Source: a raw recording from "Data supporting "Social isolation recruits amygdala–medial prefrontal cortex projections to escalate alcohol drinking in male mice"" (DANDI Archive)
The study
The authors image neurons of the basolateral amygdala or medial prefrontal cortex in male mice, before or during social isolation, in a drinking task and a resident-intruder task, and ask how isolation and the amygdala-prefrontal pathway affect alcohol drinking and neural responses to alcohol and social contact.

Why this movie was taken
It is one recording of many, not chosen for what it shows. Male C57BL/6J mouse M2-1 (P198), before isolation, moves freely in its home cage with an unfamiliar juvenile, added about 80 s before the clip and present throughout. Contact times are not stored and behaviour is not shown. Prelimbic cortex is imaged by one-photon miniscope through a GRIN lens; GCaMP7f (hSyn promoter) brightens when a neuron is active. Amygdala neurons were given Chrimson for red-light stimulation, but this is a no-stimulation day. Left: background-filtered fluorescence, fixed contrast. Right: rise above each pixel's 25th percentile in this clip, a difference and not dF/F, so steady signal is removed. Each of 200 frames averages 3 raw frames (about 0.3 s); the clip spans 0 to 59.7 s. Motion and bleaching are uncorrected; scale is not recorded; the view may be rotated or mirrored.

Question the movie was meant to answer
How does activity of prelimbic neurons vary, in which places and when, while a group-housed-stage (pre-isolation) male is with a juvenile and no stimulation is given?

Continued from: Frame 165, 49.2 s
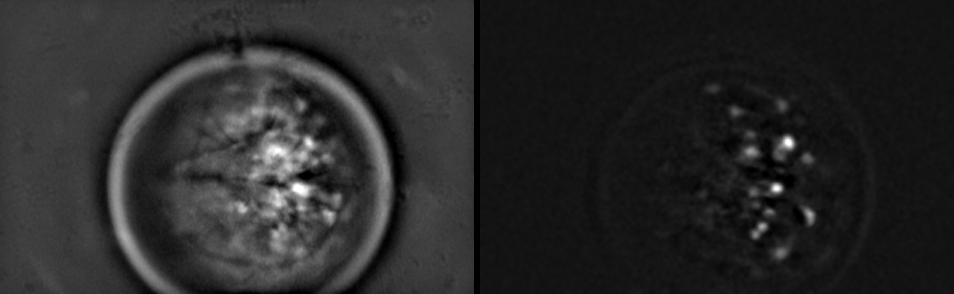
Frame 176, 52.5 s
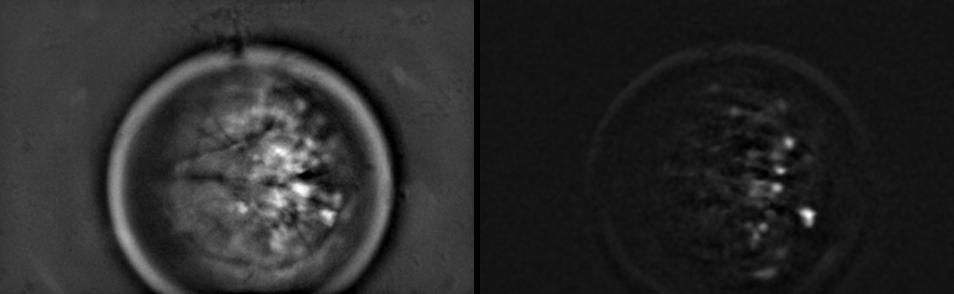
Two former leaders fire again while most other prelimbic neurons wind down. The first is the neuron that led near 12 s, between the strongly firing neuron and the bright core. It is dark at 48.6 s, visible by 49.8 s, peaks near 50.4 s and then fades slowly. Its light has the same centre and outline as in its bouts near 1 and 11 s, and the gain is several times what the tissue shift could produce, so firing is much more likely than displacement of the adjacent vessel, even though streaks appear there. The second is the cell near the lens margin. It holds as a crescent until about 50.4 s, then fills out by 51.3 s and climbs to become the brightest source by 52.5 s, probably as repeated spikes add calcium. It also brightens before baseline subtraction and is already stronger at 51.3 s, when the rim signal is weak, so it is probably firing, although the dark patch clearing beside it suggests that displacement helped restore its shape.

A small cell joins the lower pair by 50.4 s, then fades by 52.5 s, consistent with a short burst. The strongly firing neuron and the bright core ease slowly, while the two cells that joined near 49 s fade sooner, so their bouts were brief.

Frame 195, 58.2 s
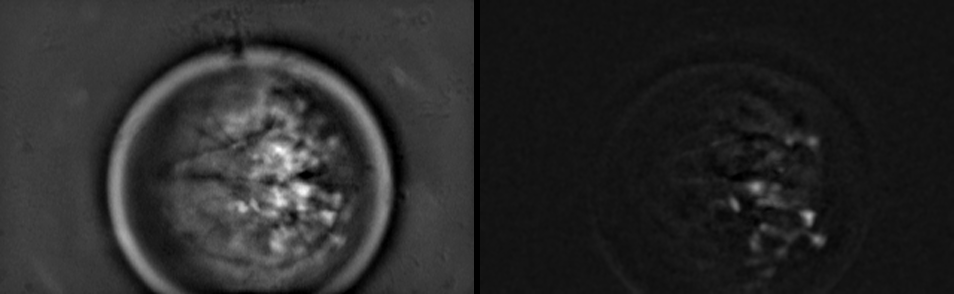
Several prelimbic neurons become active almost together, the tightest group of onsets in this clip, and then wind down slowly. Between 52.5 and 53.4 s a round central source, a curved group beside the bright core and a slender source on their inner side all strengthen, and so do several weaker sources around the lower pair. They persist at 54.3 s, when the rim signal nearly vanishes, brighten before baseline subtraction and gain far more than the small tissue shift would produce, favouring real firing. Shared input or local excitation could align them, but onsets scattered by chance could also bunch this much. Their fade over roughly 4 s may reflect tapering spikes or slow calcium clearance.

Two other cells join later: one beyond the strongly firing neuron, toward the lens margin, by 55.2 s, and one beyond the bright margin cell, faint at 56.4 s and clear by 57.3 s. The strongly firing neuron fades meanwhile, and the margin cell eases.

Thin signals linking the lower group to the margin cell rise with the central group and fade slowly with it. They do not follow the rim signal, so they are probably real fluorescence, from processes or a row of dim somata, rather than displaced vessel edges. None of this can be tied to the juvenile.

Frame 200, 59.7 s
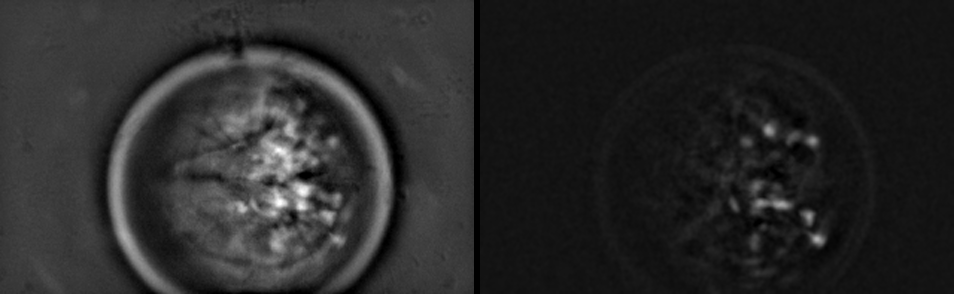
The prelimbic network ends the clip still handing activity between cells, with a local row of neurons becoming active across the field from the lower group. One member brightens by 58.5 s beside a steadier cell, which itself gains at 59.7 s. A second, farther in, is faint at 59.1 s and strong by 59.4 s, as expected for a burst; it sits where the far-side cell fired near 31 s, so that neuron is probably active again. A third is faint at 59.4 s and clear at 59.7 s. These successive onsets could reflect shared input arriving at different strengths, but do not show one cell driving the next.

Beside the curved group, a cell starts by 58.2 s and climbs to 59.4 s where cells came on near 4.8 and 17 s, a site silent during the recruitment at 53 s. A member of the curved group itself gains by 59.4 s, and together they form the bar. The central source joined to the group in the earlier recruitment keeps fading, so that alignment was brief. The outermost margin cell gains as its neighbour eases slightly.

These gains exceed what the slight tissue shift at 59.7 s would produce, so firing is likely in each. The thin links fade while the margin cell stays bright, so they remain unconfirmed as processes.

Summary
Prelimbic pyramidal cells and interneurons integrate inputs from regions including the amygdala. Spiking admits calcium, which GCaMP7f reports with a rapid rise and slower fall. Here a sparse, shifting set of neurons was active in one part of the lens field. Four or five strong sources opened the clip, others joined by 1.5 s, and most had dimmed by 10.8 s. A small neuron active near 1 s then fired again from 11 s; an adjoining soma joined by 12.6 s and held to about 17 s as the first declined. Activity passed between cells from 17 to 38 s, including a margin cell that brightened abruptly at 25.2 to 25.8 s. Another neuron dominated from 40.5 to about 46 s and then declined, and the neuron of 1 and 11 s returned at 49.8 s. The tightest group of onsets came at 52.5 to 53.4 s and faded over about 4 s. A local row became active at 58.5 to 59.7 s. Many cells were not new: several sites lit two to five times. No network-wide volley was visible. Lateral tissue movement was less than a tenth of a soma's width, enough to make streaks and dark patches but not the main signals.

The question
The movie answers this partly. It shows where and when activity varied: signals concentrated on one side of the field, with different cells leading at 0, 12.3, 25.8, 44.4 and 59.7 s. Neighbours often changed in opposite directions, as at 5.7, 12 to 17 and 42 to 45 s, so the variation is largely cell by cell. Onsets grouped loosely at 17, 21, 35, 44 to 46 and 53 s, but the largest groups are no bigger than randomly timed onsets would give. The movie cannot say whether the juvenile drives any of this, because contact times are missing and no pre-juvenile period is shown. Nor can it show an effect of isolation or amygdala input. The faintest changes at 17.1 s and around 44 s may be movement, and quiet regions may lack labelled or focused cells.

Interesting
1. Signals fell slowly, with half-times of about 3.6 s (middle half of fits 2.7 to 4.5 s) and similar values in another mouse and in this mouse on a stimulation day. GCaMP7f falls by half in about 0.1 s in cerebellar boutons after brief stimulation (PMC12045362), so either firing tapers in most cells or calcium clears slowly after heavy firing. Level stretches, as in the adjoining soma at 13 to 17 s, are better evidence of sustained spiking. Confidence is high for the slow falls and low for their cause. Electrical recording alongside imaging would test it.

2. The same neurons returned: one at 1, 11 and 50 s, another at 10, 33 and 48 s, with matching centres and outlines. Their close neighbours often had other time courses. Recurring participants could belong to ensembles driven by repeated inputs; in other work, with the same indicator and juvenile visitors, prefrontal neurons kept their social modulation across meetings (PMC12218259). Confidence is high for the returns and low for a social cause. Scored contacts, source separation and comparison with shuffled traces would test it.

3. The opening group faded within about 11 s, and although some members fired again later, they did not all return together. The network could be adapting to the juvenile, but the clip began well after its arrival, and chance turnover is possible. Bleaching alone is unlikely because later cells became just as bright. Confidence is low; repeated introductions with an object control and scored contacts would test it.

